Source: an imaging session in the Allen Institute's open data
# Somatostatin cells whose favourite picture depends on where the eye points

A somatostatin interneuron in this mouse's visual cortex answered one photograph with an 18% rise in fluorescence when the eye pointed one way. When the eye pointed the other way, the same photograph drew 1%, and the cell preferred a different picture. Most of its neighbours also changed their preference. Somatostatin (Sst) cells are often described as broad poolers that report how much is happening in the surrounding cortex. These ones were sensitive to shifts of the retinal image of very roughly ten degrees, and eye position predicted their responses about three times better than running did.

The same cells held a second surprise. After an hour of modest responses to flashed pictures, they answered a short film far more strongly. Their response to one passage roughly tripled within five minutes of repetition, a rise only partly explained by changes in running.

## The circuit and the experiment

From other work, Sst cells are inhibitory neurons that collect excitation from nearby pyramidal cells and return inhibition mainly to those cells' dendrites. Their excitatory synapses tend to strengthen during sustained firing. They inhibit, and are inhibited by, a second class of interneuron, the VIP cells. Many prefer large stimuli, which has made them candidates for the suppression that one part of a scene exerts on another.

Here 15 labelled cells were imaged with the calcium indicator GCaMP6f in a single plane of primary visual cortex. The plane lay 275 micrometres deep, around the lower part of layer 2/3, in an adult male mouse that was head-fixed on a running disc.

For an hour, one of eight natural pictures flashed for 250 ms every 750 ms. The mouse could earn water by licking when the picture changed, and 193 flashes were omitted without warning. Five minutes of grey screen came before and after the task, followed by ten showings of a 30-second film. The pictures were not the training set. The mouse had met them in two earlier sessions, so they were only recently familiar.

The mouse was active but performed badly. It ran for 86% of the task and made about 16 rapid eye movements, or saccades, per minute. It cut two thirds of its trials short by licking too early. It licked in time for 22 of 231 changes and for 3 of 33 sham changes, about 9% in each case. The session therefore shows the circuit of an alert, moving animal that was earning little from the task.

Signals below are percentages of a cell's resting brightness, after removing the glow of the surrounding tissue. A "response" is the rise from just before a flash to 130–360 ms after its onset. Background light made the percentages small, so comparisons mean more than absolute sizes. One cell behaved unlike the rest and is treated at the end. Averages refer to the other 14.

## Pictures drive the cells, and missing pictures do not

Thirteen of the 14 cells responded to at least four of the eight pictures, typically to six. Their average signal began to rise within 100 ms, reached half its height at about 130 ms and peaked just after the picture vanished. The pictures were matched in luminance, yet the average response ranged from 5.4% for the best to 0.7% for the worst. They are numbered here in that order. The cells differed enough that their responses to one held-out flash identified the picture 46% of the time, where chance is 12.5%.

No cell responded to an omitted flash. Their signals simply went on decaying. VIP cells in this task are known to ramp up during omissions of familiar pictures (Garrett and colleagues, 2020). The Sst cells here behaved as though they needed actual visual input, with no sign of expecting it.

## Eye position rewrites most cells' preferences

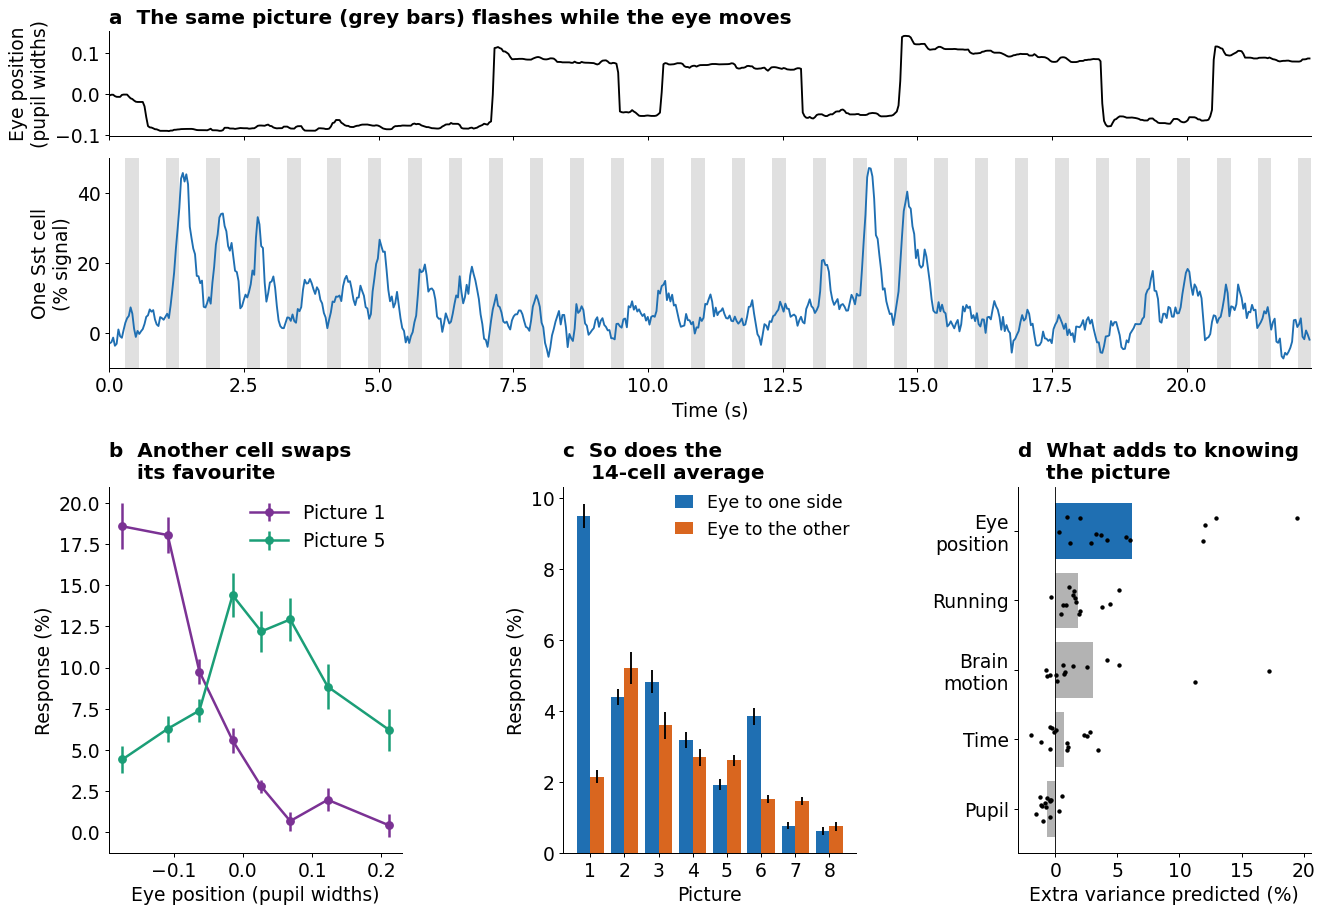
The top of the figure shows a chosen stretch in which one picture flashed repeatedly while the eye jumped between two positions. The cell's large responses came when the eye was on one side, or just leaving it. Over the whole hour, this cell answered picture 1 with 19% in the fifth of flashes when the eye was farthest to that side, and with 1% in the opposite fifth. The two positions lay a little over a quarter of a pupil's width apart. The estimate of ten degrees comes from the size of the eye and is uncalibrated.

Eye position did more than turn the cells up or down. The cell in panel b lost its response to picture 1 as the eye moved across, while its response to picture 5 peaked near the middle of the range and remained the larger from there on. Eleven of the 14 cells swapped favourites between the two positions, in a way that held on flashes not used to choose the favourites (nine to twelve, depending on which flashes were set aside). Averaging across cells did not remove the effect. The group's response to picture 1 fell from 9.5% to 2.2%, while its responses to some weaker pictures rose.

Picture identity alone predicted 11% of a cell's flash-to-flash variance on held-out data, on average. Knowing eye position added 6.2 percentage points on average, about 4 in the typical cell and as much as 20 in one. Running added 1.8 points, brain motion 3.0 and pupil size nothing. All 14 cells gained more from the true eye record than from time-shifted copies of it, although in three the gain was only about a point or less.

The obvious rivals do not account for this. Eye position still added 6.4 points after running, pupil, brain motion and time in the session were allowed for together. The effect was also immediate. Eye position one flash earlier or later had only a quarter of the predictive power, so slow changes in arousal or focus cannot be responsible.

The likely mechanism is simple. A saccade slides a different part of the photograph over each cell's receptive field. A signal about eye position itself should act similarly on all pictures, but shifting all of a cell's responses together supplied only one of the six points, and scaling them together only two and a half. These cells therefore seem to pool over a region, or a set of features, narrow enough for a modest shift to matter. That agrees with the finding that Sst cells are sensitive to how well a stimulus is centred on them (Dipoppa and colleagues, 2018). Receptive fields were not mapped here, so their size remains an inference.

## Movement amplifies the visual response

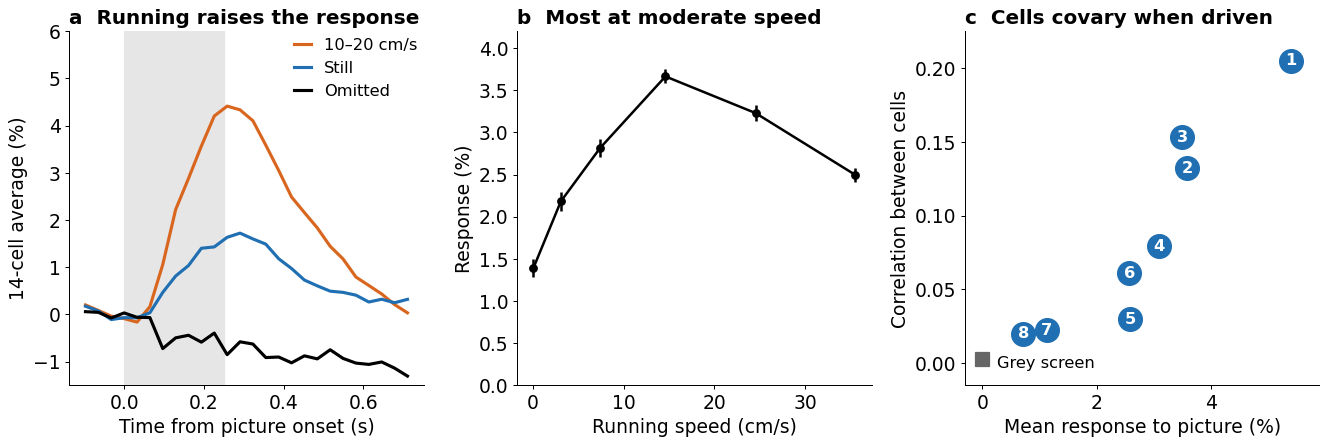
The cells' average response was 1.4% when the mouse stood still and 3.7% when it ran at 10–20 cm/s. Thirteen of the 14 cells showed an increase. The difference remained when flashes accompanied by licking or brain movement were set aside. Faster was not better, however: above 30 cm/s the response fell back to 2.5%. That decline need not be an effect of speed. Nearly all the fastest running came in the first half hour, and most of the decline disappeared once picture, time, eye position and brain motion were allowed for, whereas the gap between standing and running stayed.

Running did little without a picture. It raised the average signal by about 0.1 percentage points during the first grey period and by 0.7 during the second, mostly through three cells.

Saccades had a similar conditional effect. A flash arriving within three quarters of a second after a saccade drew 3.8%, compared with 2.6% after the eye had rested for three seconds. Eye position, running and the other measured variables explained about two fifths of that difference. A saccade across the grey screen produced only 0.3%. Sst cells were the class most often responsive to saccades in a large survey (King and colleagues, 2023). In this field, the larger effect was on the response to the next picture.

A simple account of locomotion holds that it excites VIP cells, which silence Sst cells. These data go against that account and agree with Dipoppa and colleagues, who found that running increases Sst responses to large stimuli. Probably extra excitation during movement outweighs any extra inhibition from VIP cells. It could come from nearby pyramidal cells or, as in those authors' model, from outside the local circuit. None of these partners was recorded here.

## The cells fluctuate together when they are driven

When one cell gave an unusually large response to a picture, the others tended to do so too. The mean correlation between these fluctuations was 0.12, and 87 of the 91 pairs were positive. Time-shifted records gave less than 0.01. The closest quarter of pairs were more alike than the most distant quarter, at 0.14 against 0.08.

This coupling depended on the stimulus, as panel c above shows. It was 0.21 for the most effective picture, 0.02 for the least effective and essentially zero on the grey screen. Part of that trend is expected, because measurement noise dominates when cells are quiet. But the identity of the best-coupled pairs also changed with the picture. The pattern across pairs reproduced well between separate samples of the same picture, with a correlation of 0.68, and less well between different pictures, at 0.30.

Eye position accounted for about a quarter of the shared fluctuation, and all the measured variables together for about half. The cells did not fall into convincing fixed teams. One apparent split into two opposing groups tracked movement of the brain, and was probably caused by cells shifting into and out of focus. The likeliest source of the remaining coupling is common input from whichever pyramidal cells a given picture recruits.

## A picture change redistributes activity among the cells

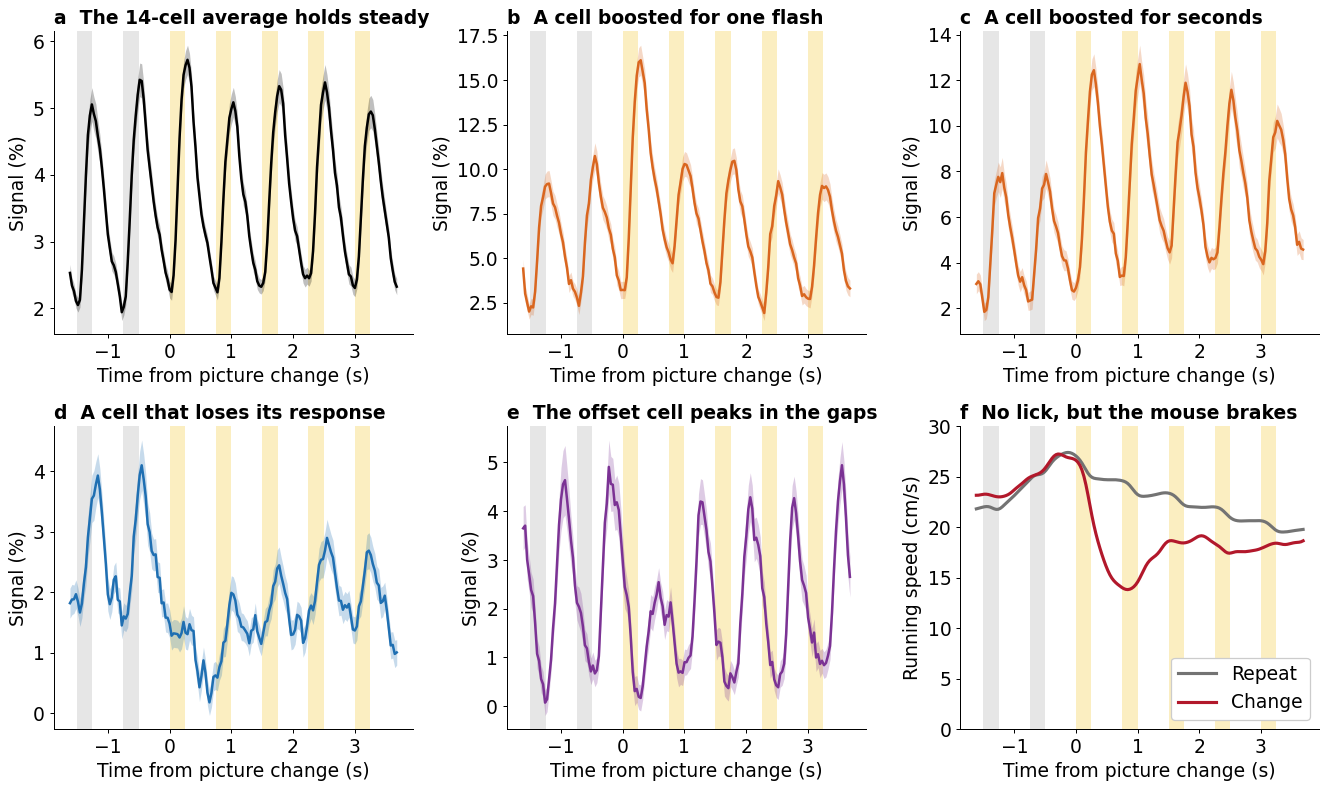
In this figure, grey bars mark the old picture and yellow bars the new one. Across 236 changes, including five with free rewards, the cells' average response was 2.8%. Their response to the same pictures after several repeats was also 2.8%.

That steady average concealed opposite behaviours. One cell responded 1.8 times as strongly to the new picture and had lost the boost by the second flash. Another responded 1.6 times as strongly and took several seconds to settle. A third lost its response altogether, from 1.9% to about zero, and regained it gradually over roughly ten flashes. Two more cells were consistently reduced.

A pause was enough to set the third cell back. On the flash after an omission, its response was less than half the usual size. The two boosted cells gained nothing from such a pause, once the fading calcium from earlier flashes was allowed for, so their boost seems to need a different picture.

Depressing and sensitizing Sst cells are known to coexist in visual cortex (Heintz and colleagues, 2022). A plausible explanation here is that the boosted cells inherit picture-specific adaptation from their inputs, while the reduced cells need repeated input to build a response. If the two kinds contact different targets, a change could redirect inhibition without altering its total. That last step is a guess.

The mouse noticed more than its licking suggests. On 119 changes when it was running briskly and did not lick, its speed half a second to a second later had dropped by more than half 58% of the time. The same happened on 18% of comparable repeats. This braking also moved the brain, which complicates the cellular result. Both boosts and the loss survived allowance for movement, but the third cell's deficit was nearly halved and the first cell's boost shrank somewhat. The average response did not detectably differ between the few rewarded detections and the other changes.

## A film drives the cells harder, and one passage gains with repetition

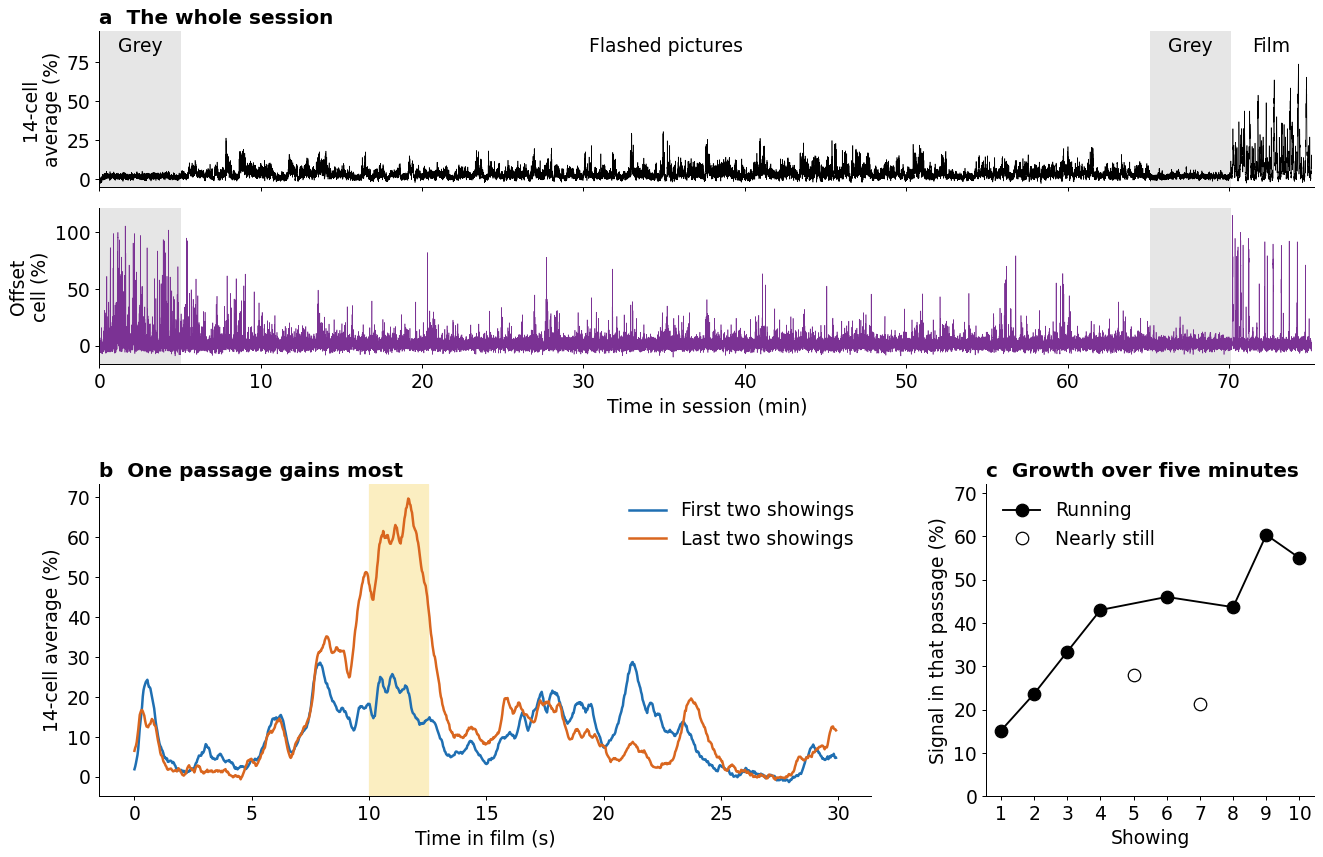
Fourteen of all 15 cells reached their highest signal of the session during the five minutes of film, despite having had a full hour of pictures. The 14-cell average peaked at 74% in the film and at 31% in the task. For the typical cell, the best moment of the film gave about seven times the signal of its best picture. Calcium accumulates during continuous stimulation, so this need not mean seven times the firing rate. It does show that an ordinary flash used only a small part of these cells' range. Sustained, moving input is what their facilitating synapses would be expected to favour, although the pupil was also about a quarter wider than in the task, so arousal may have helped.

The response also grew. During the most effective passage, 10 to 12.5 seconds into the film, the average signal was 15% on the first showing and 55% on the tenth. All 14 cells were higher on the tenth. On both showings the mouse ran through the passage at about 21 cm/s, with similar eye position and pupil size. Over the eight showings in which it ran, the rise was almost uninterrupted. The two showings in which it nearly stopped fell well below the trend, though on one of them the eye was also far to one side.

That passage was singled out after the fact, but shuffling the order of showings produced so steep a trend anywhere in the film only about once in a hundred tries. The growth was largely confined to this part of the film. The whole-film average rose from 10.4% in the first three showings to 14.4% in the last three, and more than four fifths of that gain came from the six seconds around the passage. The remaining 24 seconds showed no overall trend, with some moments gaining and others weakening. The troughs between responses did not rise, which argues against drifting brightness, and the flashed pictures had produced no steady growth over the preceding hour.

The mouse's behaviour changed too. In the five seconds before the passage it ran at 13 cm/s on the first three showings and at 29 cm/s on the last three. Allowing for such recent running removed a third to a half of the growth and left a trend of only modest statistical strength. Running is unlikely to be the whole story, because the signal had already doubled by the third showing, before the mouse sped up.

Sst cells in layer 4 are known to become more active as a grating becomes familiar over days (Hayden and colleagues, 2021). The growth that running leaves unexplained could be a fast relative of that process, in which part of a repeated sequence recruits progressively more dendritic inhibition. It might come from strengthened excitation onto Sst cells, from fading VIP inhibition or from an unmeasured change of state. Ten showings in one mouse cannot distinguish these.

## One contrary cell, and one that only seemed silent

The fifteenth cell ran against the others in nearly every respect. Its signal fell while a picture was on and peaked about 300 ms after the picture disappeared, as panel e of the change figure shows. This rise averaged 3.3%, was roughly halved after a picture change and was absent when the flash was omitted. It was therefore an after-effect of the picture, most likely of its ending, and not an anticipation of the next one.

During the opening grey period this offset cell produced 94 large calcium transients, while the other 14 cells produced almost none. In the grey period an hour later it produced just one. The pupil was by then about a third wider, so the mouse may have been in a different state. The cell had dimmed by about a third, but it had not been lost from view, because it gave full-sized transients in the film minutes afterwards. Then, as its neighbours' film responses grew, its own shrank from 11.3% in the first three showings to 3.5% in the last three.

One guess is that the other Sst cells inhibit it, so that it rebounds when they stop and fades as they strengthen. Against this, its rebound on a given flash was unrelated to the size of their response, and their activity cannot readily explain its silence on the late grey screen. It may be a different kind of neuron. This mouse line labels a small minority of fast-spiking interneurons (Hu and colleagues, 2013), and the cell's elongated outline could also be that of a thick dendrite.

No cell was unresponsive to everything. One appeared to ignore all eight pictures, averaging only 0.3%. Yet it answered picture 2 with 3.3% when the eye was far to one side, and it reached 55% in the film. All 15 cells followed the film reproducibly from one showing to the next. Judged on picture averages alone, this cell would have been called silent, when the task probably just seldom gave it the input that drives it.

## What this field of cells suggests

These are 15 cells in one mouse on one day, and calcium in a cell body is an indirect measure of the inhibition it delivers. Within those limits, the local Sst population followed the retinal image closely, was amplified by movement and carried no signal for an expected picture that failed to arrive. Some of its members adapted in opposite directions over seconds, and its response to one passage of a repeated film strengthened over minutes, partly in step with running. If the cells' output follows their calcium, the dendritic inhibition in this patch of cortex is redrawn with each glance, even when the picture on the screen stays the same.

